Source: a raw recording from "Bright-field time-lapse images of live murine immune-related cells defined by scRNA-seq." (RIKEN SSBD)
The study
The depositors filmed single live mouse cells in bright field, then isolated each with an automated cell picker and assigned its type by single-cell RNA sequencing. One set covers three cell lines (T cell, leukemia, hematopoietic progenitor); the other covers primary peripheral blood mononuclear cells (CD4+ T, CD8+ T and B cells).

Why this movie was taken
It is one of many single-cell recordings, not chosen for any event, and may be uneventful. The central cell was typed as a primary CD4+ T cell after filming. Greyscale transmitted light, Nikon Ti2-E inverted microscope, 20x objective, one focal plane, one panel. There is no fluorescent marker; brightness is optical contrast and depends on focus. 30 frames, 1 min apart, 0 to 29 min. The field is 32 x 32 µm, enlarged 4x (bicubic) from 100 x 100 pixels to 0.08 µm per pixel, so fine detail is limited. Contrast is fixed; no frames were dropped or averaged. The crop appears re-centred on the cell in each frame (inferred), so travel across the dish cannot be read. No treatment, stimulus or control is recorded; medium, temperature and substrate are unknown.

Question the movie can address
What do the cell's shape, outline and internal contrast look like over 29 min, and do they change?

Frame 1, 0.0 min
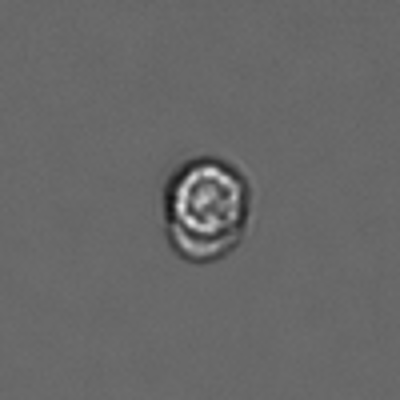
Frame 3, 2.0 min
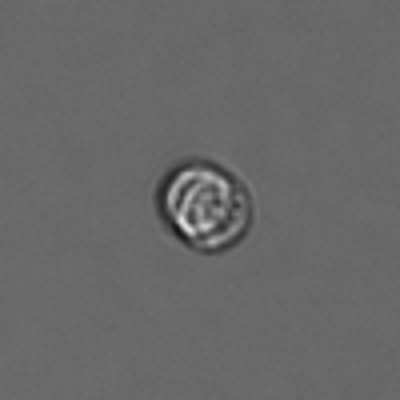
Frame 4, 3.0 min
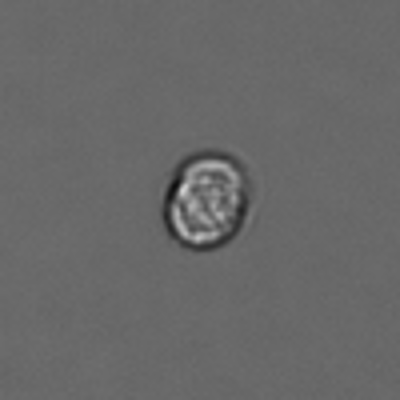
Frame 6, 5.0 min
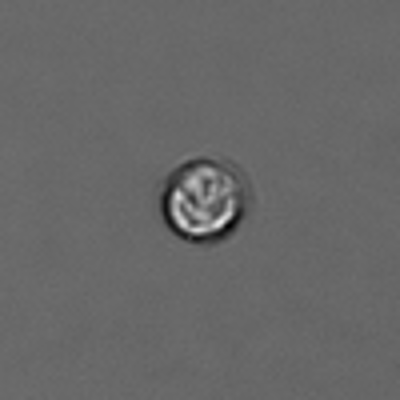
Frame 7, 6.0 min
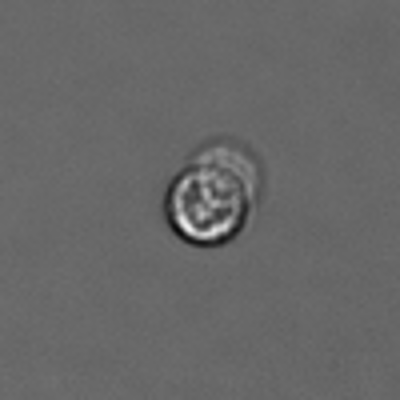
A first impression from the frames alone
The two outlines may swap roles: the cell that stays could be the initial 'cap', not the initial sharp body. Seen: at 0-1 min the compact body with a complete rim lies at one end of the pair and the smooth cap at the other. At 2 min the two outlines nearly coincide, with crescents on both flanks. At 3 min the smooth lobe is at the end where the body had been, and the mottled body is at the end where the cap had been. The notes read this as a second cell sliding across the T cell. Inference: the two cells could instead keep roughly their own ends while their heights or focus change, so that the original sharp cell becomes the lobe, fades and leaves. The tracked object would then switch identity between 1 and 3 min, and comparing the T cell before and after would not be valid. The crop is re-centred and frames are 1 min apart, so neither course is established. A single rolling two-lobed cell also remains possible.

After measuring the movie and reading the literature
Which of two overlapping cells stayed is uncertain
At the start of this one movie two round outlines overlap, and the images do not settle whether the outline that looked sharpest at first is the cell that remained or the one that blurred and disappeared.

The tests that would decide this, an uncropped field, the picker log and a doublet check of the transcriptome, are not available, and the finding rests on one event in one movie. What follows narrows the choices but does not settle them.

Two round outlines overlap at the start. A complete bright ring is uppermost with a cap below; by 3 min a smooth lobe is on top and a mottled body below. Two discs fit these frames clearly better than one, and the footprint falls from 49-53 to 41-45 um2 once only a round cell remains. The first reader's description holds.

Part of the reader's difficulty can be removed. The faint fixed background registers in all 29 steps, showing a travel of about 10 um per minute. Its cause is not known. Even in these coordinates both courses fit the normal scatter, so position does not decide.

Appearance gives a conditional answer. If each object kept its sharpness from one minute to the next, crossing is disfavoured in 7 of 7 steps, reaching the observed value in 0-2 of 40 simulations. If the objects exchanged sharpness as they crossed, the fit is as good as for staying in place, again in 7 of 7 steps. Sharpness in the later lone cell has little memory and interior texture none, so such an exchange cannot be dismissed. Two arguments that seemed to favour staying in place are withdrawn: the order of the outlines and the steady fade of the upper rim both depend on labels set by height in each frame. One test, from 1 to 3 min, also fits staying in place poorly. What remains in favour is that the first body has a stronger top rim than the survivor in any of 22 later frames, which a height change could also produce.

A single two-lobed or blebbing object is a serious rival. A neighbour that had merely stopped would have stood out at 9.6 standard deviations in the next frame and is absent. It may have retracted, hidden below, or left the crop or focal plane.

Cropping, enlargement and 1-min sampling limit identity but do not create the two outlines. None of five other movies showed such an event in the frames viewed. The record is silent and no paper was found. Identity swaps in tracked T cells are a known hazard (PMC11809811); only this instance is added. In this movie, features before about 8 min should not be assigned to the sequenced cell without further records.

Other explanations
1. Second cell slides across; the initial sharp body stays (about 0.25). Needs the two to exchange sharpness during the overlap at 1-3 min. With that exchange it fits 7 of 7 steps as well as the leading reading; without it, 0-2 of 40 simulations per step reach the observed value. The rim ratio at frame 3 (log ratio 0.59) is within the lone cell's lighting asymmetry (0.39 +/- 0.51), so it does not speak against sliding.

2. One two-lobed cell or stuck pair that turns, or a bleb that retracts (about 0.28). For: the axis turns, the texture is renewed every minute, and no departing neighbour is seen. A neighbour that simply stopped would lie about 34 native px up in frame 9; pasting the frame-7 lobe there gives 9.6 sd, at half strength 5.0 and at quarter strength 2.6, against 1.5 observed. So it did not merely stop in focus; it retracted, hid under the cell, left the crop or left the focal plane. Against a permanent lobe: none returns in 21-22 later frames, area 41-45 um2.

3. Artefact of cropping, splicing or enlargement (about 0.02 for the two outlines). No repeated consecutive frames, and the background registers throughout. The crop does hide true travel, and 1-min sampling with 4x enlargement does limit identity.

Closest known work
PMC11809811 (DeepKymoTracker; opened as passages) is the nearest. Same: identity swaps are named as a hazard when tracking motile T lymphocytes. Differs: lineage tracking by neural network; no cell is picked and sequenced. Left as new: only this one instance, in a film whose label comes from later sequencing.

PMC11355451 (opened as passages). Same: displacement recovered from the image content without markers. Differs: whole fields, not a crop following one cell.

PMC11520405 (PostFocus; not opened, abstract only). Same: motile immune cells go out of focus in label-free films. Differs: not about identity.

PMC10371227 (not opened, abstract only). Resolves overlapping yeast in bright field; different organism and aim.

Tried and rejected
- 'The upper object stays upper' as evidence: withdrawn, because the labels come from sorting by height in each frame.
- Steady rim fade as independent evidence: withdrawn for the same reason, and it is not smooth after correction for lighting angle.
- Interior texture as an identity mark: no memory at 1 min.
- Step sizes in background coordinates: both models fit.
- Two-radial-profile decomposition: gives usable separations in frames 2-6 only, misses the pair at frames 1 and 7, and splits the lone cell at frame 21. A first version returned nothing.
- Two-disc fit on lone cells: also improves slightly (frames 9-12), so only the large gains in frames 1-4 and 7 count.
- Registration limited to 20 px: failed for most pairs; extended in a check.
- Template match without controls: replaced by controls and simulations. All simulations reuse frames of one lone cell, add intensities, and make the upper object the stronger in the first frame, which is not so at frames 6-8.
- Source of the 10 um/min travel: not resolved. Plate-8 CD8 cell 10.0, 2.4 um/min; plate-8 CD4 cell 0.0, 0.0; plate-5 B cell 7.8, 5.4; plate-5 CD4 cell 0.0, 0.1; plate-2 CD8 cell 3.4, 6.9.

